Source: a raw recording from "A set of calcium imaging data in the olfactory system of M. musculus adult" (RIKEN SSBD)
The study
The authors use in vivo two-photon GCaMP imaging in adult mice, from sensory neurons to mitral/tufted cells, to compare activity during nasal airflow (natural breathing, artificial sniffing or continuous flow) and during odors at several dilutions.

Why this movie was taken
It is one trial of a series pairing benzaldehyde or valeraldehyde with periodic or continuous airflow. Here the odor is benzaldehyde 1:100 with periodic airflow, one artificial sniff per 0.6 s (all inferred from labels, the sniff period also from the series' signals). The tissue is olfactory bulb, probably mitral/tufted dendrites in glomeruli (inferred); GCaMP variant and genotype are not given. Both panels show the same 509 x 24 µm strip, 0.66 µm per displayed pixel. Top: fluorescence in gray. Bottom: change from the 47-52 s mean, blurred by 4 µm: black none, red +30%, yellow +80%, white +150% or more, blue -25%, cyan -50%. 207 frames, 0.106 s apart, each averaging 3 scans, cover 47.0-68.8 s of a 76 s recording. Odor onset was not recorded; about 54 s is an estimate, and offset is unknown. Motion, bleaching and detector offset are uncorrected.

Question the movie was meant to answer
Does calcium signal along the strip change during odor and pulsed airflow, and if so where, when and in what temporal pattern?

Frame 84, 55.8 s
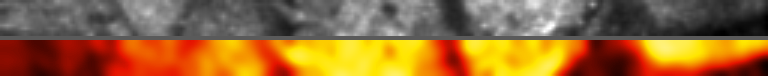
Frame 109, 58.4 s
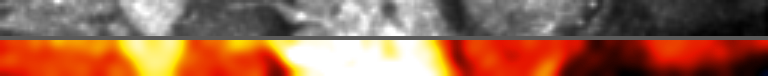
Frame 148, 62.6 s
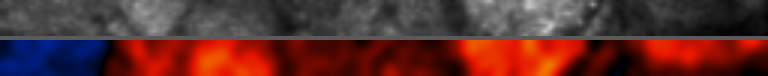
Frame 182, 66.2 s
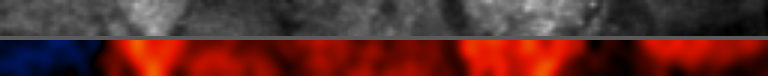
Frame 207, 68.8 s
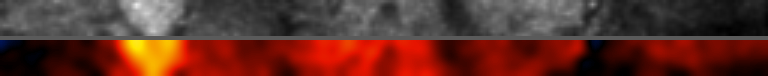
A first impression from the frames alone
The lobe loses one beat, then gains a larger airflow-paced rhythm than before odor. Frames: the lobe drops to near or below its mean by 61.3 s, rebuilds to about 60-65% by 62.1 s, and cycles to 70-75% through 66-69 s, far above its pre-odor 10-15% swing. The middle had the larger odor response but recovers to only about 30%, so the aftereffect does not scale with odor drive. Inference: clearing odor should decline rather than regrow, favoring enhanced airflow sensitivity or circuit gain; steady residual odor in a high-affinity glomerulus, or an early dip from transient inhibition, remains possible.

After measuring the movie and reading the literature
Smell leaves a bulb patch pulsing harder
In two of two trials in one field, after a benzaldehyde pulse of about six seconds a patch of mouse olfactory bulb dipped for about one sniff and then pulsed with each puff of air more than twice as strongly as before, as several other patches also did to varying degrees; whether trace odor, the circuit or the sensor's response curve causes this is untested.

Mouse olfactory bulb signals can follow nasal airflow without odor. Here one patch, probably a glomerulus, was followed through about six seconds of benzaldehyde with a puff of air every 0.6 s.

What matters first: odor at the nose was not measured and no clean-air flush or airflow-only trial is available, so the cause is untested.

The event itself is real in 2 of 2 trials in one field. When odor ends the next beat shrinks to a shoulder, the signal dips below baseline at 61.3 s, and beats rebuild over about four sniffs to a plateau 2.3-2.5 times the pre-odor swing. All 11 post-odor cycles in each trial exceed every pre-odor cycle, with little decline before the movie ends.

Several measurements narrow the claim. Growth is not confined to the patch: 4 of 6 regions grow in both trials, one is uncertain and one falls. The middle region's weak recovery belongs to one trial only. The patch's mean also rises, so swing relative to mean grows only 1.3-1.4-fold. A supralinear indicator leaves a real increase for most settings tested, but with a large constant background it could explain nearly all of it.

The left region follows the same air yet loses 15-25% of its swing, so stronger puffs cannot explain the result. The patch's cycle phase advances during odor and returns afterward. This is clear against the left region but nearly absent against the right region, which shifts too. The waveform returns toward its earlier shape fully in one trial and half-way in the other. These favor airflow timing without proving it.

Trace odor stays nearly as likely as a circuit aftereffect. In the valeraldehyde movie, a different field, strongly odor-driven blocks grow 1.3-1.8-fold while the blocks with the largest airflow swing fall. Under continuous flow, 3 of 3 movies show an odor-driven region that falls and then regrows without rhythm. Both fit either explanation.

Processing is an unlikely cause. Averaging three scans and smoothing act equally before and after odor, saturation is small and in-plane shifts are mostly 0.2 px or less. The strip is one narrow plane, so depth shifts are untested, and the excerpt stops at 68.8 of 76 s, so duration is unknown.

The nearest paper opened, PMC13066794, already reports persistent glomerular afterimages. What is left as new is an enlarged sniff rhythm after odor, not found in the passages read. The presumed source paper could not be opened.

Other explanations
1. Trace odor acting on sensitive glomeruli after brief OFF inhibition: about 40%. For: 4 of 6 regions keep a larger swing and 5 of 6 a raised mean in both trials; in movie 31 growth is in odor-driven blocks; weak odor can peak late, like airflow (general knowledge). Against: little decline in swing over about 6 s, dip below baseline first, left region falls. Not excluded. Regrowth under continuous flow fits either this or a delayed OFF response.

2. Indicator nonlinearity on a raised calcium level, without any change in real modulation: about 10% alone, likely a contributor. Test run: for F = b + c^n with b = 0, calcium swing still grows 1.74-1.85-fold (n=2) or 1.59-1.69-fold (n=3). It reaches about 1 (0.95-1.04) only for a pedestal near 70% of baseline F with n of 2.5-3. The true pedestal is unknown, so this is not excluded. Separately, a raised mean need not enlarge swing: movie 27 dimL, mean x1.29 and fitted swing x0.83, though its windowed ratio is uncertain (1.36).

3. Stronger puffs, in-plane motion, bleaching, saturation or display: under 5%. A small depth shift is untestable but would have to repeat with the odor in both trials.

4. Lost beat as an airflow gap: unlikely. The right region keeps peaking at 60.65 and 61.29 s in 28 and near those times in 27, and the middle in 27 shows a beat at 60.97 s.

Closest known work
Nearest opened: PMC13066794. Two-photon imaging of mitral/tufted dendrites in mouse glomeruli; OFF responses and odor afterimages persist for many seconds and are anticorrelated with ON responses. Same: tissue, persistence, regional differences. Differs, and what is left as new: a larger sniff-rate rhythm after odor under artificial airflow, in a patch excited both during and after odor; passages read do not describe this. It cites Patterson et al. 2013 (PNAS), not opened.

PMC7378796 (opened, passages): sniff-locking with and without odor; no post-odor increase in passages read.

PMC3578271 (opened, passages): OFF and inhibited responses in juxtaglomerular neurons, not a lasting rhythm change.

PMC4585128 (opened, passages): glomerular odor responses fall for minutes after 30 s of odor, the opposite sign.

PMC3027679 (opened, keyword search without match): nasal flow rate reshapes odor responses.

PMC6397952, PMC5719977 (opening only): concentration-change and history effects.

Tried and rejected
Calling the effect specific to one glomerulus: withdrawn, 4 of 6 regions grow in both trials. Patch versus middle as proof that the effect does not scale with odor drive: dropped, middle mean +0.31 and +0.80. Timing as strong evidence for airflow drive: weakened, depends on reference region. Indicator nonlinearity as the whole cause: needs a large pedestal, not excluded. Movie 31 to follow the patch to 82 s: different field. Patch-to-middle windowed phase after odor in 27: unusable, -79 +/- 120 ms. Valve gap for the lost beat: rejected.

